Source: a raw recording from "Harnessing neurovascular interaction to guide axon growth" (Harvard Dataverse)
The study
The authors grow microvessels from human brain endothelial cells (hCMEC/D3) and GFP-labelled human brain pericytes in collagen/hyaluronan gels in microfluidic devices, with or without interstitial flow, and test their barrier function. No neurons or axons are described in this assay.

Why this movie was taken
It is one of several fields from one device in a barrier assay, recorded with and without thrombin; not every field need contain a lumen. This is a high-hyaluronan gel grown under flow, day 5. FITC-dextran (4 kDa) with 10 U/mL thrombin is perfused through the gel, outside the vessels, at 1 µL/min (per the file name). Grey is 488 nm fluorescence: GFP pericytes and dextran share this channel; endothelial cells are unlabelled, and dye-excluding cells or lumens look dark. Single confocal plane, 1.66 µm/pixel, 59 frames, 60 s apart, 0 to 58 min; time 0 is frame 1 and perfusion onset is unrecorded. Contrast is fixed, gamma 0.7; up to 60% of the field saturates. The movie is unregistered; an abrupt view change at frame 8 is an artefact (inferred sample or focus shift).

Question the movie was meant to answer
How does dextran signal change over time in the gel and inside any vessel lumens during perfusion with thrombin?

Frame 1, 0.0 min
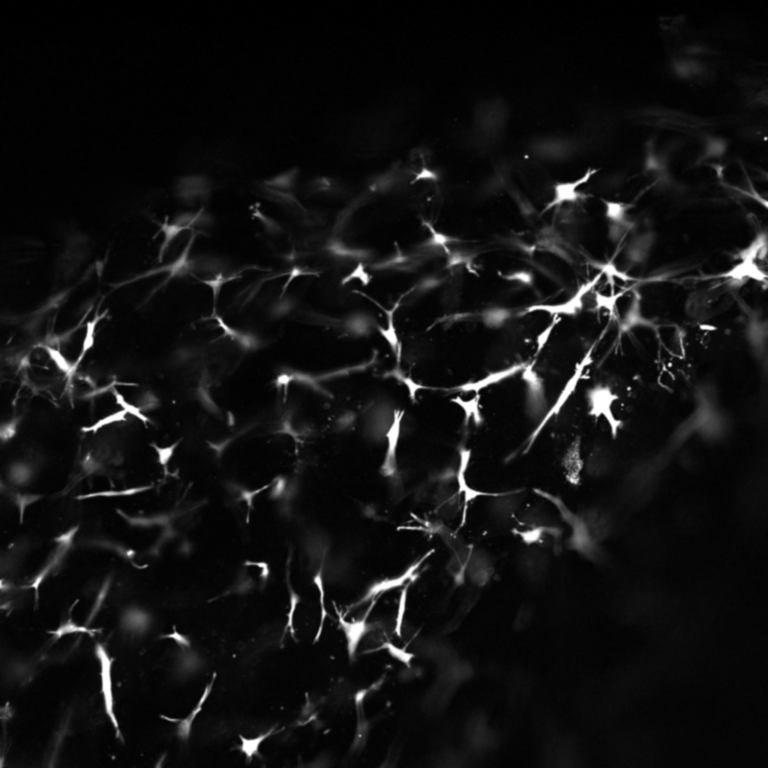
The system is a small piece of engineered brain microvasculature: human brain endothelial cells and pericytes share a collagen gel rich in hyaluronan, after five days under interstitial flow. In the body, endothelial junctions seal the vessel wall, while pericytes wrap it from outside and help stabilise it. Thrombin is known in other endothelia to cleave PAR1 and drive RhoA-dependent contraction, pulling junctions apart. Here it arrives with 4 kDa dextran through the matrix, so any leak would run inward, from gel to lumen. A sealed lumen should stay dark while the gel around it brightens; a leaky one should fill.

At this moment the dextran has not visibly reached the gel, since the matrix between cells is almost black and nearly all the signal comes from pericyte GFP. The pericytes have spread in three dimensions, some star-shaped with several branches, others long spindles, and some touch or overlap end to end as chains. Those chains might trace unlabelled vessels, but could equally be pericytes linking to one another; no lumen can be identified yet. Blurred cells lie above or below the plane. One granular, speckled body among sharp neighbours is probably a dying cell or its debris.

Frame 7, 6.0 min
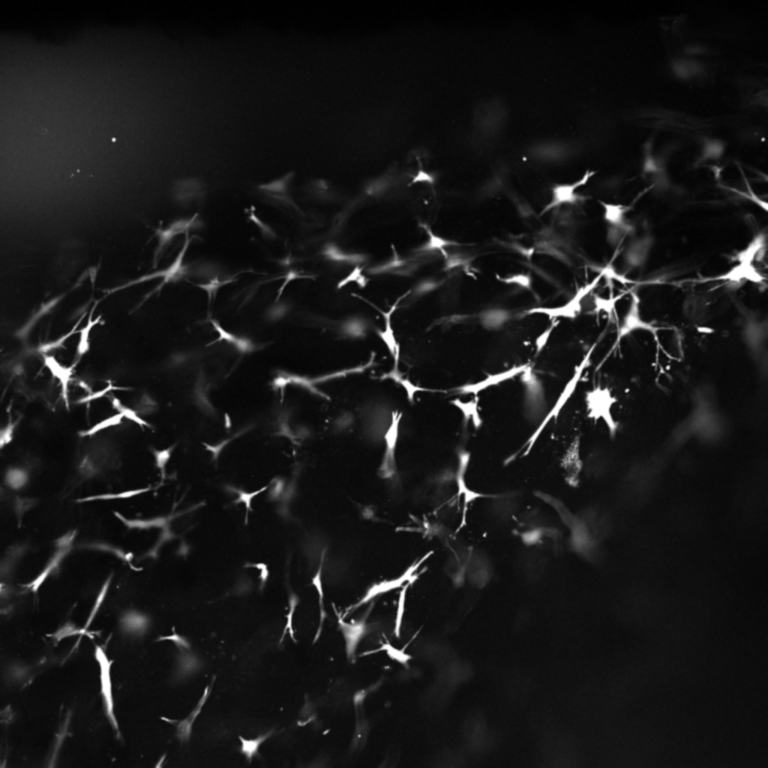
Dextran has begun to reach the tissue from two sides. Between 1 and 2 minutes a faint haze appears both in the pericyte-free zone along the upper border and across the open region on the opposite side. It then dips slightly, and by 6 minutes only the zone beyond one end of the pericyte band brightens strongly. That zone could be a fluid channel or cell-free gel. The unsteady build-up and few new specks there probably reflect incoming perfusate, with the specks perhaps carried debris. Among the pericytes the matrix rises only slightly and stays nearly dark, so little tracer has penetrated the cellular gel. The barrier is not yet being tested there, and darkness cannot yet be read as a sealed lumen.

Thrombin travels in the same fluid but is unlabelled and, being larger, should diffuse more slowly than 4 kDa dextran, so most cells have probably met little of it. The pericytes keep their branches and contacts, with no clear contraction. They shift together by a few micrometres while some sharpen and others fade, which fits a slight shift of the gel or focal plane better than individual cell movement.

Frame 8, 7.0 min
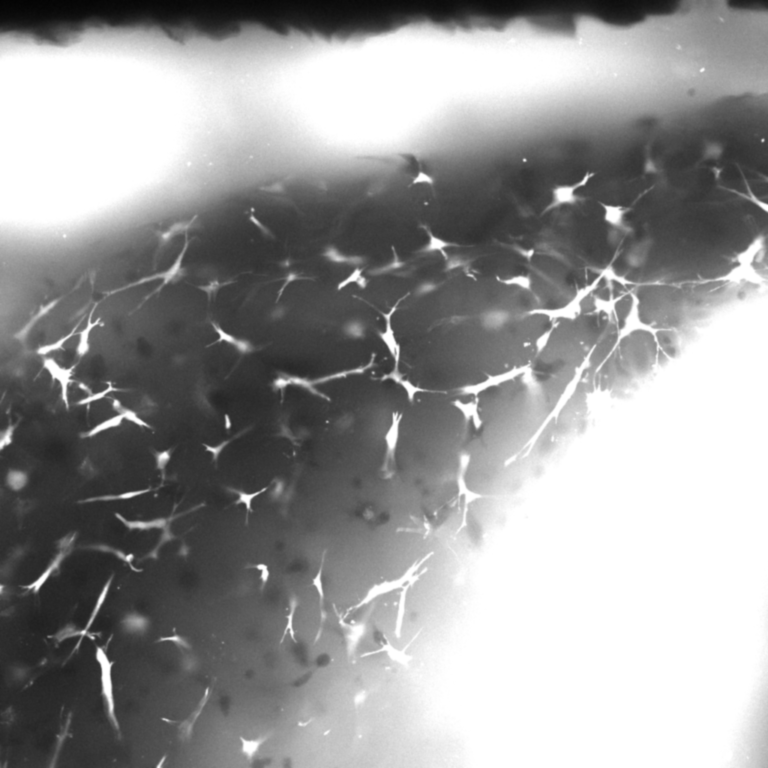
Dextran now arrives in bulk, bathing the pericyte-bearing gel from two sides. Tracer saturates much of the cell-free zone along its upper border and a larger region on the opposite side, then fades into the gel, leaving the band's interior dimmer. A black ragged rim beyond the border zone takes up no dye and is probably the device wall. The ragged margin on the second side is mainly the limit of detector saturation, because out-of-focus pericytes visible a minute earlier lie beyond it. Diffusion of a 4 kDa dextran would cover only about 100 to 150 µm in a minute, so the deeper signal probably includes flow-driven entry or glare from above and below. Neighbouring fields of the same device brighten in the same minute, and the pericytes here keep nearly the same positions and focus, so a view shift alone cannot explain the brightening.

The tracer also reveals small rounded or elongated dark bodies between pericytes, probably unlabelled endothelial cells, single or clustered, that exclude dye. None is clearly a lumen, so barrier function remains unjudged. Thrombin presumably arrives too, yet the pericytes still in view show no contraction.

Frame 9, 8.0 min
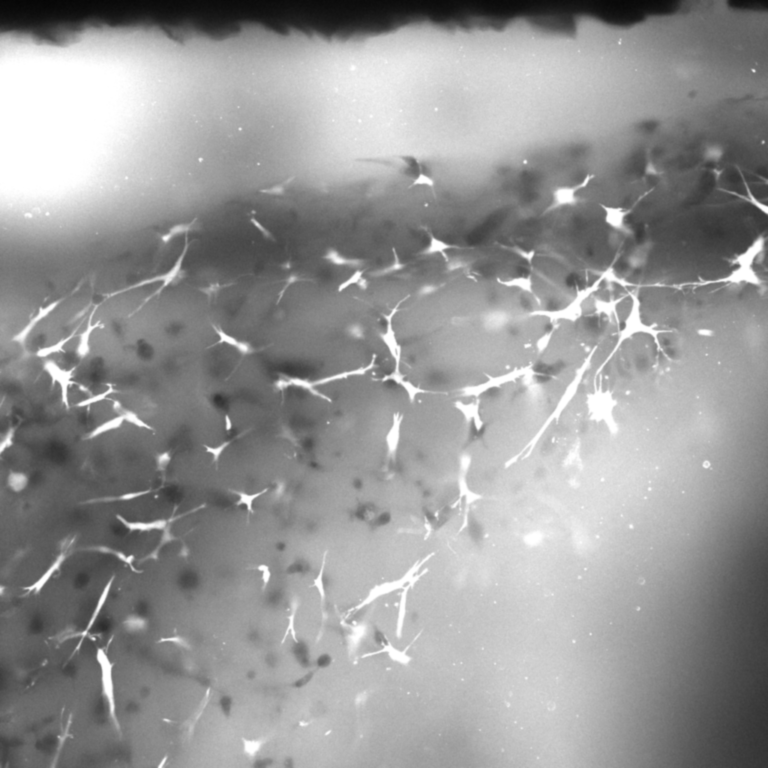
Dextran is evening out: the gel among the pericytes brightens across the band, more than doubling its signal deep inside within the minute, while the saturated regions along both sides dim, except at one end of the upper border. These opposite changes argue against a simple gain shift. They fit tracer spreading into the matrix while the fluid outside is diluted or unevenly supplied, though less glare from other planes could contribute to the dimming. As saturation lifts on the open side, a spiky pericyte and blurred cells show within it again, so cells above or below the plane extend beyond the sharply focused band.

With more dye around them, many more dye-excluding bodies stand out. Most are compact and rounded, probably unlabelled endothelial cells, while a few elongated ones, including one beside a pericyte, could be short endothelial cords. None shows a wall around a lumen, so darkness here means exclusion by cells, not proof of a barrier. The pericytes keep their branches, with no visible contraction.

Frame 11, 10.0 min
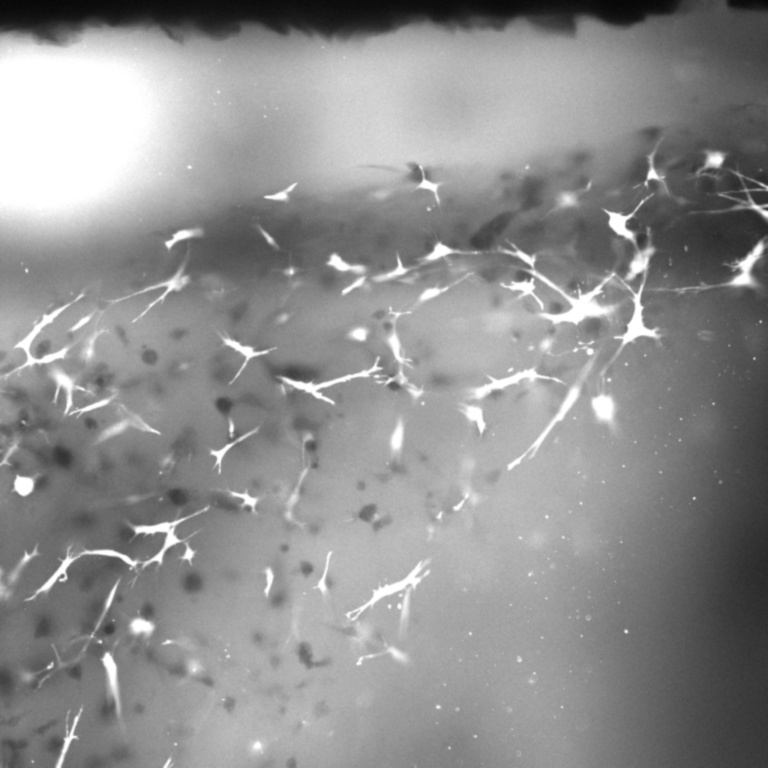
Dextran is redistributing rather than simply filling the gel. The open side keeps dimming over these two minutes, while the matrix deeper among the pericytes holds its signal or brightens slightly and the saturated pool at one end of the upper border widens. Supply is therefore uneven, and beside the dimming side the gel is now as bright as or brighter than the fluid, so tracer could begin diffusing back out there. Specks on that side change position every minute, which supports moving fluid.

The gel itself has begun to shift: the pericytes slide together by roughly 5 to 10 µm away from the device wall, which stays in place, so stage movement is not the cause. Fluid pressure or swelling might push the gel, but nothing here measures either. The slide brings other cells into the plane: pericytes near the upper border sharpen while the spiky cell and several neighbours blur. The spiky cell's apparent loss of processes is therefore not evidence of thrombin-induced contraction.

An elongated dye-excluding body under the upper border now stands out more clearly. It may be an endothelial cord or vessel segment, but without a resolved wall and lumen its darkness cannot show whether a barrier is holding.

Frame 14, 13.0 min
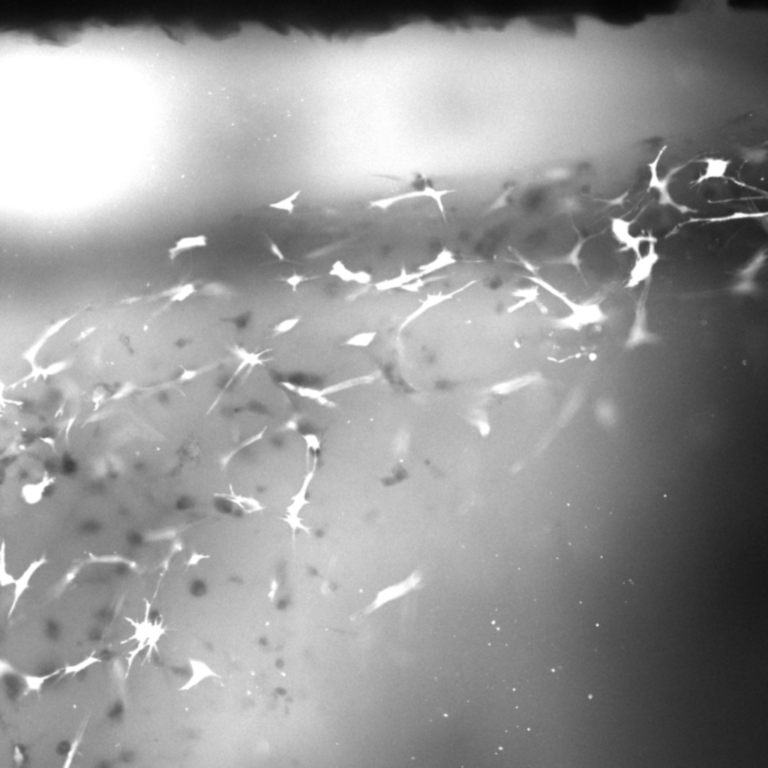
Dextran keeps shifting toward the upper border: the cell-free zone there brightens and a second pool approaches saturation, the gel among the pericytes brightens modestly, and the opposite side keeps dimming. A dimmer strip persists between the border zone and the deeper gel, so tracer is not simply diffusing inward from that border. The strip holds its distance from the device wall while pericytes slide past, so device shape or uneven glare may contribute. The deeper dextran probably entered earlier from the opposite side, or from above or below.

The pericytes show no convincing thrombin response. The long spindle and its round neighbour fade progressively without retracting, while a blurred cell on the far side of the band resolves into a many-spiked star. The band meanwhile slides roughly another 13 µm against the unmoving wall. Such opposite changes within three minutes fit the gel and focal plane shifting relative to one another, not retraction or sprouting.

The possible endothelial cord under the upper border blurs out by 13 minutes, so its loss is not evidence of filling. No lumen is resolved, and barrier function remains unjudged.

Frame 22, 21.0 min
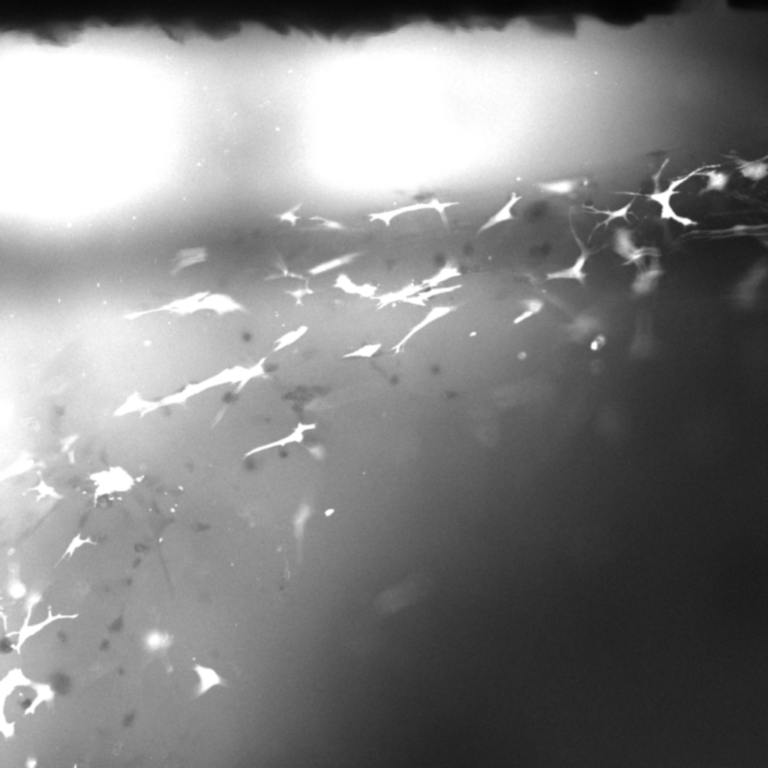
Dextran is now strongly polarised across the tissue, and the loss on the open side has spread into the gel. The open side loses tracer quickly to about 17 minutes. The gel margin and part of the deeper gel then dim as well, while the far corner of the open side has already begun to brighten again by 18 minutes. Meanwhile the border pools widen and the gel at the band's end beneath the first pool brightens to local saturation. This fits a weakened supply draining the open side and its gel margin, continued delivery at the band's end, and a first return of tracer from beyond the view. The specks on the open side disappear by about 19 minutes, so flow there has weakened or the plane has left the fluid.

The gel keeps sliding past the fixed wall, by roughly 20 µm over these eight minutes, but slows toward the end. Different pericytes therefore come into view: a long chain and a compact cell sharpen, while the clump at the band's far end blurs. The many-spiked star becomes a blurred round spot; passage out of the plane explains this best, although thrombin-induced rounding cannot be excluded for that one cell.

Thin dark lines near the compact cell could be dye-excluding endothelial processes, but no lumen is resolved.

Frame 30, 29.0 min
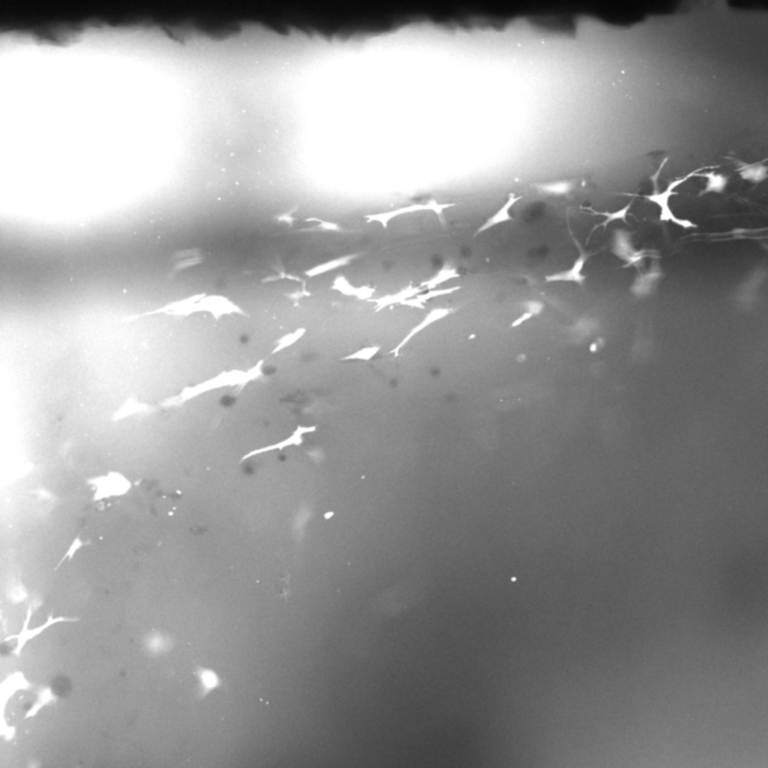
Dextran keeps returning to the open side, so the earlier loss there was a temporary drop in supply, not lasting depletion. The recovery already under way at the far corner spreads across the open side and builds steadily. It is brightest at the far corner, with a dimmer trough between that corner and the gel. Back-diffusion from the gel alone would not produce that trough, so fresh perfusate probably enters from beyond the view while some tracer spreads out of the band. A few specks appear there in single frames, a weak hint that fluid is moving again. With the border pools still saturated and the pool at the band's end widening, the contrast across the tissue weakens.

The gel comes nearly to rest against the device wall, moving only a few micrometres in these eight minutes. Many pericytes under the upper border keep their branches, showing no obvious thrombin contraction. Deeper, the clump loses detail, a small star blurs, and the thin dark lines and several dye-excluding bodies nearby fade together. This fits a slow change in the depth being imaged better than retraction or dye entry. Other dark bodies beside the long chain persist, but without a resolved lumen they do not test the barrier.

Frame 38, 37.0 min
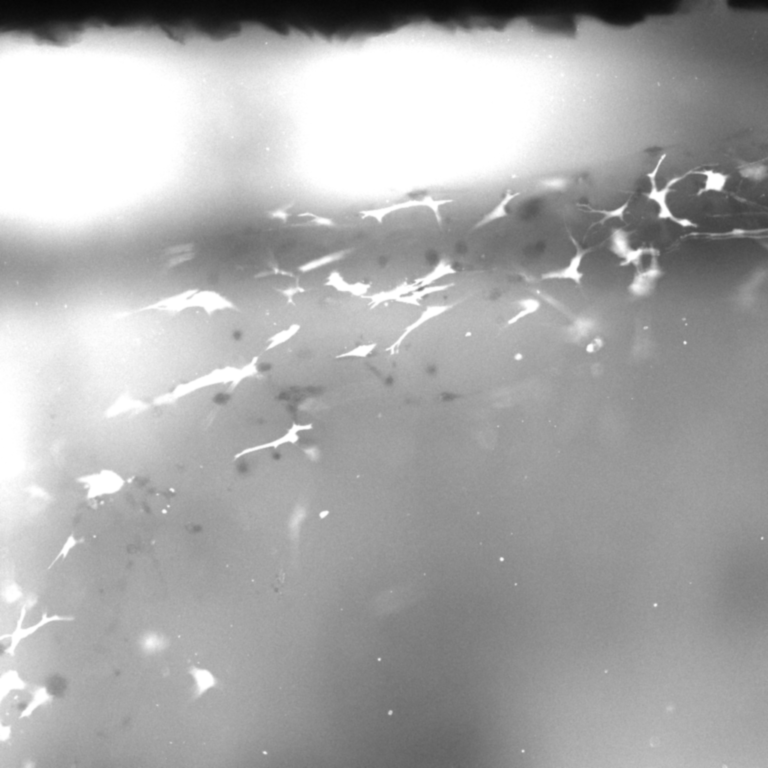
Fresh dextran keeps refilling the open side, and a small extra pulse crosses the gel on the way. At 32 minutes the deeper gel brightens abruptly, by about a quarter in one minute, and then falls most of the way back by 35 minutes. A neighbouring field rises in the same minute, so a brief surge of supply fits better than a local event. The open side rises throughout, though the far corner levels off from about 34 minutes, and the trough between that corner and the gel becomes shallower. Specks return from about 31 minutes and occupy new positions each minute, which supports renewed fluid movement. The border pools remain saturated, so any further rise inside them is hidden.

The dye-excluding structures reappear: a thin dark line joins a round body below the pericyte chain, a small dark spindle sharpens nearby, and dark patches return beside the compact pericyte. Their earlier fading was therefore probably a change of plane, since dye-filled structures would not readily darken again as the surrounding dextran rises. They may be endothelial processes or short cords, but no walled lumen is resolved to test the barrier.

The gel has reversed and slides slowly back, by roughly 8 to 13 µm, past the unmoving wall. The pericytes keep their branches, and a blurred round one regains angular corners. None shows clear thrombin-driven contraction.

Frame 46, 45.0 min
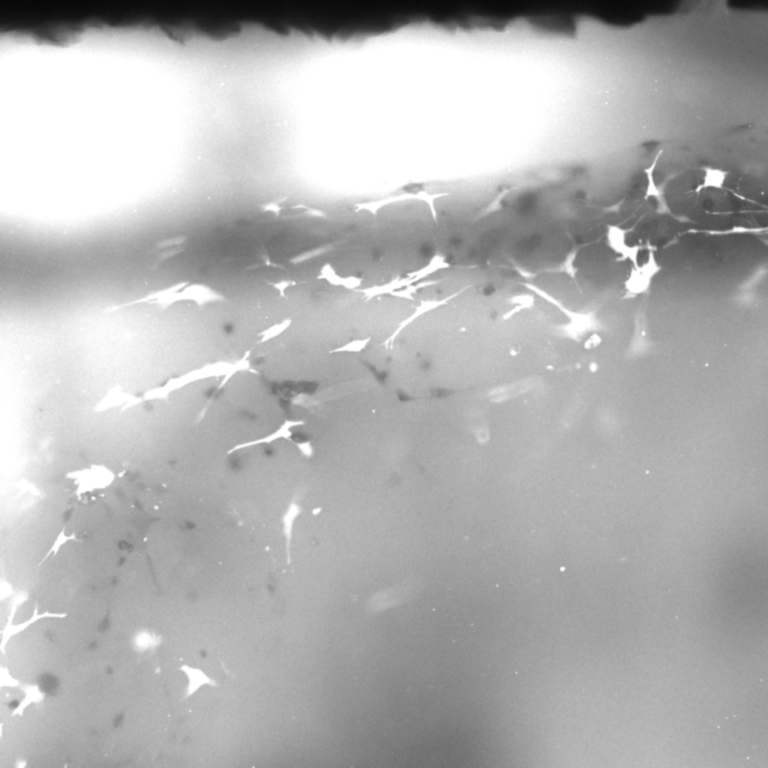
Dextran keeps filling the open side, but more slowly, so supply and spread there are probably approaching balance. The trough between the far corner and the gel shallows slightly without disappearing, and specks still change position every minute, so the fluid is still moving.

The dye-excluding cells show more of their arrangement. The thin line, round body and small spindle now form a broken chain that tapers toward a blurred pericyte, while a dark, straight-edged patch beside the long pericyte chain gains definition. These may be endothelial cells linked into a thin cord near pericytes, though contact is unproven. They stay dark as the surrounding dextran rises, but solid cells would too; without a resolved lumen, thrombin's effect on the barrier remains untested.

The gel continues to slide back past the fixed device wall, by roughly 10 to 20 µm for most tracked cells and unequally from place to place, so it is probably deforming rather than moving as a rigid block. Pericytes near the upper border lose branches from view, while deeper ones gradually reveal bodies and long processes. These opposite changes fit cells crossing the focal plane rather than contraction or outgrowth.

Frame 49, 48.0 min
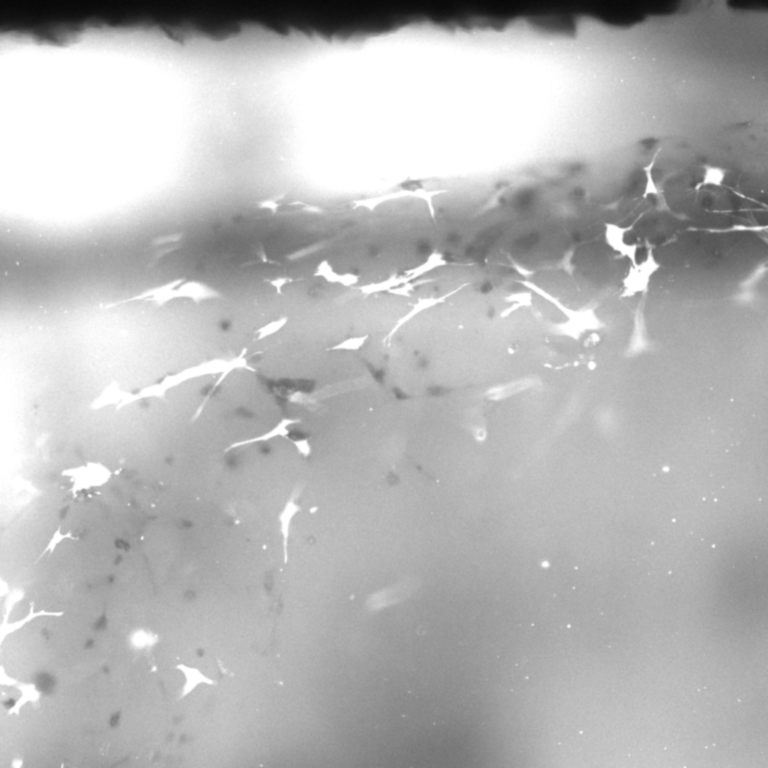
The dextran field is close to a plateau, with supply and spread nearly balanced. The open side brightens only marginally over these three minutes, and the trough between the far corner and the gel persists. Fluid there is still moving: specks become more numerous from 46 minutes and take up new positions each minute, with two larger ones by 48 minutes. They are probably carried debris or aggregates, though their source cannot be told.

The dye-excluding chain and the dark patch beside the long pericyte chain stay dark, as solid endothelial cells would, so they still do not test the barrier. A small bright-rimmed ring beyond that chain sharpens, but it is not good evidence of a lumen: nearby blurred pericytes also look hollow, so defocus or a rounded cell could explain it.

One pericyte near the upper border loses its branches while a process below a neighbouring clump resolves, as cells keep crossing the focal plane with the gel still sliding back. No pericyte shows clear thrombin-driven contraction.

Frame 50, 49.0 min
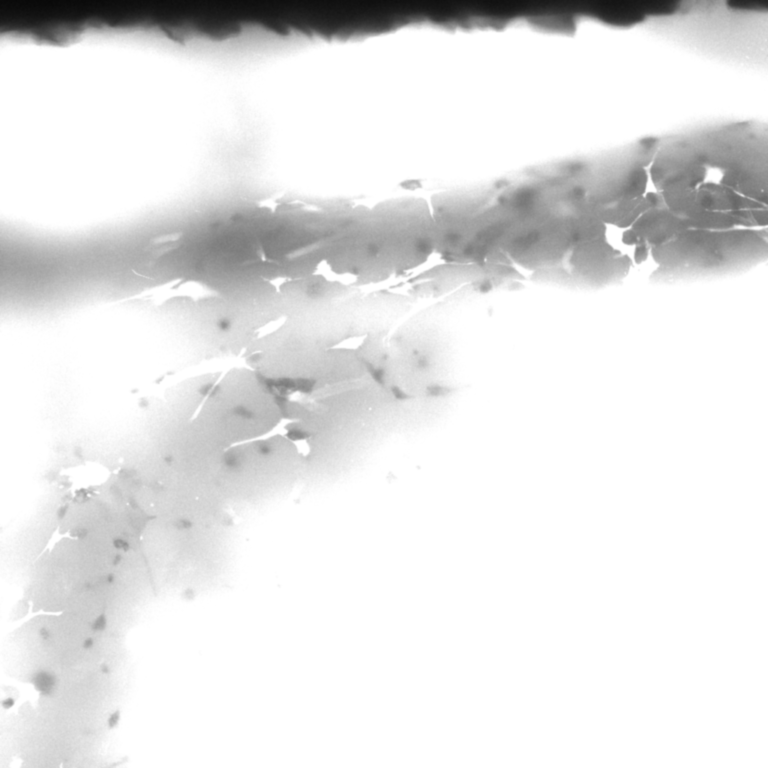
A second bulk pulse of dextran reaches the tissue within one minute, ending the near-plateau. Tracer saturates most of the open side, and the border pools widen toward the band's far end. Diffusion alone is too slow to cover that area in a minute, so a surge of flow probably delivered it, perhaps with glare from other planes. Neighbouring fields of the same device surge in the same minute, as expected if supply changed for the whole device. The dim strip between the two sides brightens only slightly along most of its length but about doubles at the band's far end, which argues against a simple gain change and shows that delivery is uneven.

Pericytes in the saturated region, and one end of the long chain, vanish into equally bright dextran; this is lost contrast, not retraction. Those still visible keep their positions and branches, with no clear thrombin contraction.

The dark patch beside the long chain and many compact dye-excluding cells stay darker than the brighter gel around them, arguing against rapid dye entry. With no lumen resolved, this shows cellular exclusion rather than an intact vessel barrier.

